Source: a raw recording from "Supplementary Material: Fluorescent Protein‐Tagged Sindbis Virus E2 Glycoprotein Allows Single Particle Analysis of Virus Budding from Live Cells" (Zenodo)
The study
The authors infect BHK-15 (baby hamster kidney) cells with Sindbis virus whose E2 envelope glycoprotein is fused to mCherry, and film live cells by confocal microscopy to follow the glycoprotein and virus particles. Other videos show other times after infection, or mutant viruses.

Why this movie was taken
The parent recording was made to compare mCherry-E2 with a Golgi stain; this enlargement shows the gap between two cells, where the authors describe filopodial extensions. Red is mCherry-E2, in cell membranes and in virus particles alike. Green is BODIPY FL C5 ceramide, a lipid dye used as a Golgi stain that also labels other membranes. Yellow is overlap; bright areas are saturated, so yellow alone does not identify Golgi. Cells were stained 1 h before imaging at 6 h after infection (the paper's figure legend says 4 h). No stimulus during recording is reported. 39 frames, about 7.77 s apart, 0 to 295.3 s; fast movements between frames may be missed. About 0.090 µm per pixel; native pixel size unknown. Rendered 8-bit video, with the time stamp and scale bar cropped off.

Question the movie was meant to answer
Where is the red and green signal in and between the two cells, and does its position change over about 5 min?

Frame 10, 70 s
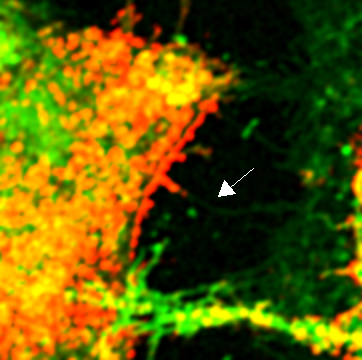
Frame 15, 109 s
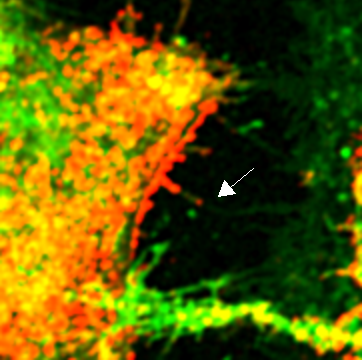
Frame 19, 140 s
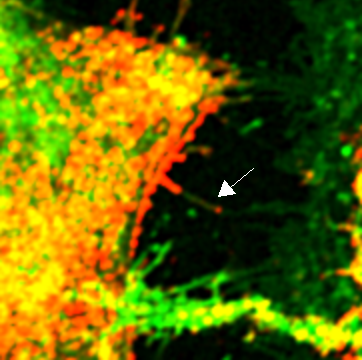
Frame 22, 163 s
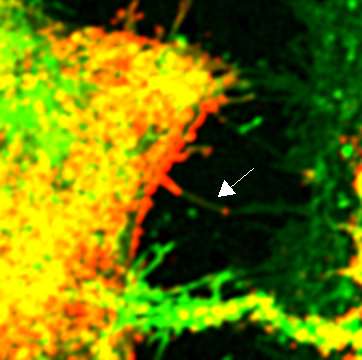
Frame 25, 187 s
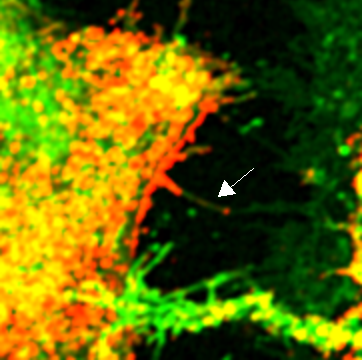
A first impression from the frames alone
The same stub releases E2 bodies twice, about 190-200 s apart, along one track. Seen: at 54-85 s a small E2 body forms at the stub's end, waits there for about 30 s, then moves out as the travelling tip. From about 249 s a second E2 body necks off the same end, waits, and from 272 s moves out at about 0.05 µm/s, close to the first body's 0.06 µm/s. A smaller E2 spot trails it by 295 s, and the stub's thick part looks shorter. Inference: my notes favoured passive stretching of one filopodium, but the similar waiting, necking and speed also fit repeated release of E2 bodies from a reservoir along a reused track. Against this, bead and tip start and pause together in the last frames. Two events are too few to call periodic.

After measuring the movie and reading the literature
Two beads leave one virus-protein stub, attached
In one Sindbis-infected cell, a single protrusion rich in viral surface protein twice gave up a bright bead along one thin stalk, but neither bead was seen to come free: the first was the tip of the growing stalk and the second moved in step with that tip, so this looks like one filopodium lengthening in two bouts, with the cause untested.

What cannot be tested comes first. Actin, capsid and other planes were not imaged, the movie ends during the second event, and there are two events from one stub of one cell. The cause of the motion, the identity of the beads and any rhythm are therefore open.

The two departures are real. In the first, a separate E2 bead forms at 62 s at the end of a thick, E2-rich stub, waits to 85 s, and travels at 0.063 µm/s to a plateau near 7.5 µm. In the second, a neck deepens at one fixed place from about 249 s, with a hint at 233 s, and a larger bead moves about 1.2 µm by 295 s at 0.033 µm/s overall, with a smaller spot behind it.

Neither bead (0 of 2) is seen to be released. Bead 1 is the front of new membrane: at 14 of 14 sampled positions the lipid signal steps up within about one frame of its arrival, while static dots keep their brightness. A faint strand lay along the path beforehand; which cell it belongs to is inference. Bead 2 moves in step with the distant tip: over 8 steps r is 0.88 (permutation p=0.001) with a slope of 1.2-1.3. Uniform stretch would need at least 2.3, so the reader's passive-stretch alternative is rejected in that form. Bead 2 is about two to three times brighter, and only its departure shortens the stub, by about 0.7 µm.

I favour one filopodium lengthening in two bouts, about 65%. Evidence against it: the slope is above 1; the last step is not shared; tip and stub end were barely coupled before bead 2 separated; stalk texture was uninformative; and the stub lengthened between events while total red rose, as a refilling store might. Repeated release keeps about 15%.

The file is an enlarged 8-bit rendering with saturated stub and 7.8 s sampling. Saturation can hide necks and prevents mass balance; a single focal plane, if that is what was filmed, cannot exclude some movement into focus. Enlargement smooths shapes but would not create a front that arrives in order along the path. The authors chose this region, so its frequency is unknown.

The other movie is not a fair test; two other protrusions on the same edge did not do this. The source paper, PMC4690852, opened, already describes particles moving on filopodia in this video. New, as far as read, are the second departure, the membrane front and the shared motion. Two-phase filopodial growth is known.

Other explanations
1. Repeated release of E2 bodies from a reservoir along a reused track, about 15%. For: same end and neck region, stub lengthening between events, total red along the path rising, similar peak speed, shared path. Against: 0 of 2 beads are seen to come free; bead 1 is the advancing membrane front; bead 2 moves with the tip; the two differ in brightness and in stub loss; n=2.

2. Uniform passive stretch of one filopodium, <5%. Predicted tip-to-bead movement ratio is at least 2.3 for every origin tried (0 to 2.7 µm); measured 1.2-1.3. Non-uniform stretch, concentrated at the neck, is not excluded and overlaps with the leading account.

3. Pearling of membrane around an elongating core, about 12% alone, and compatible with the leading account. For: beads, neck, trailing spot. Against: does not by itself explain the shared movement.

4. Budded virions moving on the outside of a filopodium (the source's reading), about 6% for these bodies. Against: bead 1 arrives with new membrane; bead 2 is bigger and brighter and comes off the stub. A virion or bud carried at the tip is not excluded.

5. Drift, focus or display artefact, about 2%.

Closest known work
Nearest: PMC4690852 (source; opened). Same: this recording, E2-labelled particles moving on filopodia between cells. Left as new: two departures from one stub, bead 1 as the front of new membrane, bead 2 moving in step with the tip.

PMC5651867 (opened, passages). Same: filopodia extend in two phases separated by slowing and retraction. Differs: myosin-X-expressing COS7 cells, no virus; direction changes.

PMC5158078 (opened, passages). Same: E2-positive extensions of Sindbis-infected Vero cells carrying virus-sized particles. Differs: filmed every 60 s; no bead departures in the passages read.

PMC5312085 (opened, passages). Same: mCherry-E2 Sindbis, budding from filopodial extensions. Differs: no repeated departure from one stub in the passages read.

PMC11796390 (opened, passages). Alphavirus long extensions; says how they grow is unclear.

PMC3369929 (opened, passages). Same: virus-tipped filopodia (HIV, dendritic cells). Differs: pivoting at about 1 µm/s.

PMC10585809 (abstract only). Vesicles shed from macrophage filopodium tips.

PMC4054368, tried for Martinez 2014, was not in the open collection, so that earlier alphavirus imaging is unchecked.

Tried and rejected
Ran and came out uninformative or against: stalk-texture correlation for rigid shaft motion (shifts -0.63 to +0.49 µm); stub-end against tip coupling at 155-249 s (step r=0.22). Not usable: red mass balance of stub plus beads, because of saturation (total red rises). Fit of bead 1 at 54 s failed on the streak and was ignored; fits of bead 2 at 272-295 s partly rest on near-saturated pixels. My first stretch prediction used one origin only; five origins now tried. Position correlation of 0.99 is inflated by shared trend, so step correlation is used instead.

Could not be run: actin or capsid label, other planes, 1 s sampling, longer film, raw data, electron microscopy. These are what a claim of release, rigid pushing or virion identity would need.

